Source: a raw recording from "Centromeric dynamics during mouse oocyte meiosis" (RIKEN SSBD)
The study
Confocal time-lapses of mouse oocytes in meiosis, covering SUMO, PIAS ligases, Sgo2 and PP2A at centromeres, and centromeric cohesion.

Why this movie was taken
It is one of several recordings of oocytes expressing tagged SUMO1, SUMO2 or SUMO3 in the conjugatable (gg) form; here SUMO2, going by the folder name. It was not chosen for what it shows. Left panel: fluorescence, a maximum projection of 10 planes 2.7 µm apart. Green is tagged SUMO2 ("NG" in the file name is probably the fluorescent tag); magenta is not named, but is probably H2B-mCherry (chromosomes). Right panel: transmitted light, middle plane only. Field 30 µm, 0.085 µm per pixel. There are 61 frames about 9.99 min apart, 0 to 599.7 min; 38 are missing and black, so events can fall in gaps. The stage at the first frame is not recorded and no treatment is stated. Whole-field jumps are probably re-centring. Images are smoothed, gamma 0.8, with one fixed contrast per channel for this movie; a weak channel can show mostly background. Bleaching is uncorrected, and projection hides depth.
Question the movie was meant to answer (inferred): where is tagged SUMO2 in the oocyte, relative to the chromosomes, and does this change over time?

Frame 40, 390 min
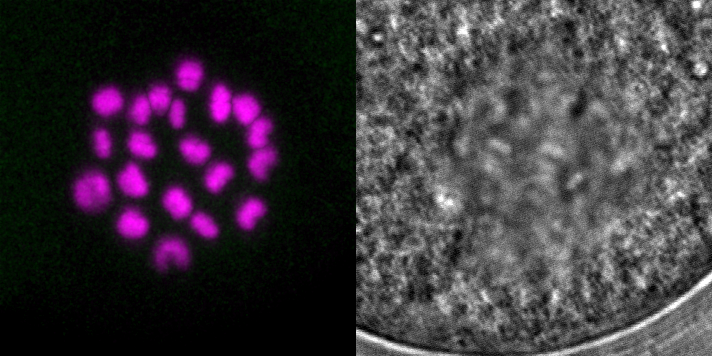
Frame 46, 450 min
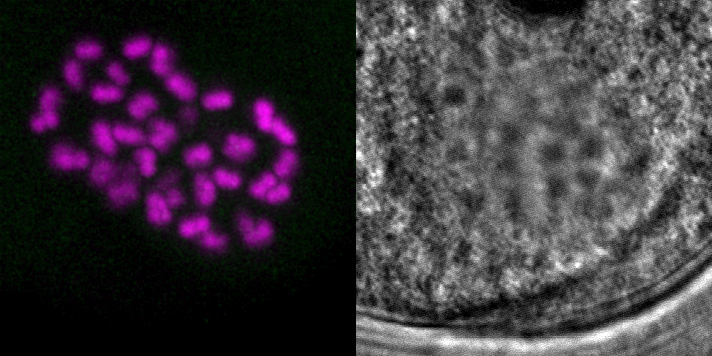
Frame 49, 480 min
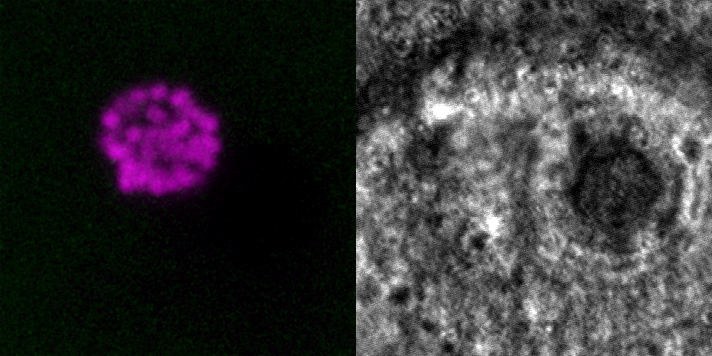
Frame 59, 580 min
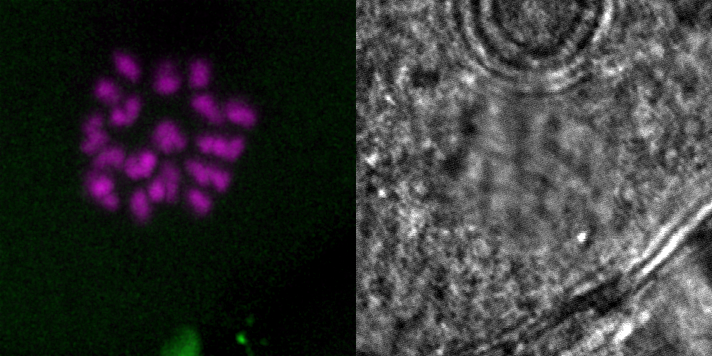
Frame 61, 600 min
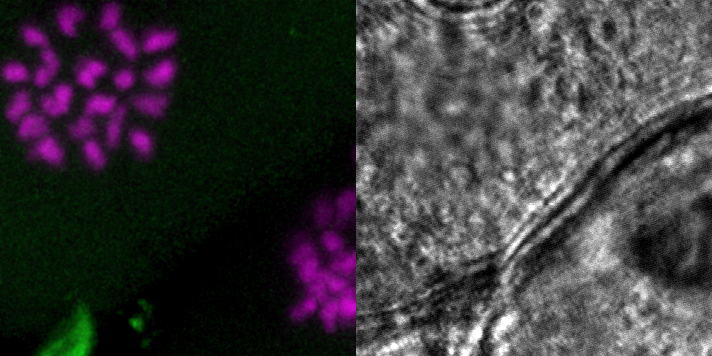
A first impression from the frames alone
SUMO2 returns briefly to the chromosomes between the two meiotic divisions. My notes record about five to eight SUMO2 foci, up to about 1 µm wide, on the packed dyads at 520 min. None as distinct was seen at 480 min, and they were gone by 550 min. The chromosomes showed no general SUMO2 enrichment from 190 to 450 min. A pulse confined to the interval between divisions suggests that SUMO ligation and removal are gated by meiotic state, for example by a dip in Cdk1. Foci fewer than dyads could be clustered pericentromeres, where cohesin must survive into meiosis II. The site and cause are inferred. Crowding also raises local signal in a projection, although discrete foci argue against simple crowding.

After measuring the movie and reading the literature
SUMO briefly returns to chromosomes between meiotic divisions
In all five mouse oocytes that divided, a tagged SUMO protein gathered on the tightly packed chromosomes after the first meiotic division and mostly faded as they spread out again, as distinct spots in the four SUMO2 or SUMO3 oocytes; this is very probably the main finding of the paper the movies come from.

When a mouse oocyte finishes its first meiotic division, the dyads kept in the egg pack together before moving onto the second spindle, and sister centromeres must stay joined meanwhile. The first reader saw tagged SUMO2 foci on packed dyads at 520 min, not clearly before or after.

What cannot be tested comes first. There is no centromere marker, conjugation-deficient SUMO, single plane or inhibitor, so the site, the chemistry and any Cdk1 control are inferred. In this oocyte the pulse is one surviving frame.

The foci themselves are real. Frame 53 has nine on the mass above six background SDs, frames 49 and 56 one each. Its 865 bright pixels exceed all 300 shifted masks (maximum 261). The SUMO/H2B excess ratio goes 0.85, 3.02, 0.21% at 480, 520 and 550 min. SUMO2 had been strong on chromatin at 20 min and faded by 190 min, so 'returns' is fair.

The rise recurs in five of five dividing oocytes: three SUMO2, one SUMO3, one SUMO1. Distinct foci appear in four of five; SUMO1 is mostly diffuse. The sixth oocyte never divided and carried chromosomal SUMO2 throughout meiosis I.

Could the maximum projection have made this? Partly. Signal peaks when chromosomes are most compact, and the ratio falls with area in four of the five. H2B explains 37% of SUMO variance at frame 53 and 61% in one sister. But frame 49 is packed, equally bright in H2B, and lacks foci; SUMO1 more than doubles its ratio at almost constant area; and H2B passes through the same projection. I give overlap about 12%. Missing frames limit the timing of onset and loss.

Other evidence narrows the wording. In two oocytes the rise starts at or before separation. The mean stays slightly above the metaphase I level afterwards in four of five, including 1.73% here at 580 min, though the foci are gone. 'Confined to the interval' is therefore too strong; 'peaks there' is supported.

This is not new. The record has no text, but the dataset matches Ding et al. 2018, whose title names a post-anaphase SUMO pathway for centromeric cohesion through the meiosis I-II transition. I could not open it; the nearest paper I opened, PMC12436617, cites it for SUMO and PIAS maintaining pericentromeric cohesin after anaphase I. A fixed-cell study reports SUMO-2/3 on chromosomes at MI, anaphase I and MII without a pulse. Only the diffuse SUMO1 rise and early start might be unprinted, in one and two oocytes.

Verdict: a good, repeated observation, almost certainly the source paper's own headline.

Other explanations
1. Compaction or axial overlap in the maximum projection (about 12%). For: pulse and compaction coincide in all five; ratio-area correlation negative in four of five. Against: frame 49 is packed with equal H2B and no foci; L19 and SUMO1 rise and fall within compact frames (SUMO1 1.93 to 4.41 at nearly constant area, frames 46-48); H2B passes through the same projection, and the ratio still rises. Residual foci after regressing out H2B are 7-12 ring SD in SUMO2/3 peak frames. Not fully excluded without planes.
2. Better visibility as local cytoplasmic signal falls (about 5% as main cause). For: low ring in L9 frames 47-52. Against: in SUMO3 and SUMO1 the cytoplasm rises at the time.
3. Red bleed-through (under 2%): H2B is brighter in MI without green foci.
4. Rising expression (under 5%): cytoplasm keeps rising while foci vanish.
5. Non-covalent SUMO binding or aggregates: not tested.
6. General chromatin SUMOylation rather than pericentromeric (about 30%): supported by diffuse signal in L9 frame 51, L13 frame 49 and SUMO1.

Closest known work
Nearest overall: Ding et al. 2018 (no PMC id found, not opened): same pathway, stage and, very likely, these movies.
Nearest opened: PMC12436617 (passages): states, citing Ding, that SUMO/PIAS maintain pericentromeric cohesin after anaphase I with unknown targets; same stage and pathway; no SUMO imaging in the passages read.
PMC11496499 (opened): fixed mouse oocytes, SUMO-2/3 on chromosomes at MI, anaphase I and MII; same protein, but no telophase pulse described.
PMC9194678 (opened, passages): SUMO at pericentromeric heterochromatin of maturing oocytes and around meiotic chromosomes; no telophase I pulse in passages read.
PMC6679583 (opened, passages): C. elegans oocytes, SUMO peaks metaphase to early anaphase in midbivalent rings, a different site and time.
PMC8629431 (opened, passages): cohesin protection after meiosis I; no SUMO passage seen.
Left as possibly new: only the weak diffuse SUMO1 rise (1 oocyte) and the early start (2 oocytes).

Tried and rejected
Crowding, bleed-through and expression tested by frame comparisons, local-cytoplasm differences, SUMO/H2B ratio with gamma undone, area correlation, shifted masks and regression on H2B: bleed-through and expression rejected; crowding weakened, not excluded. Placing foci on dyads by H2B percentile was not decisive. My first claim that all five oocytes show foci and that signal clears fully was dropped: SUMO1 is mostly diffuse and the mean stays slightly raised. SUMO1 frames 59-60 rejected as artefact. Per-plane and conjugation-deficient tests impossible here.

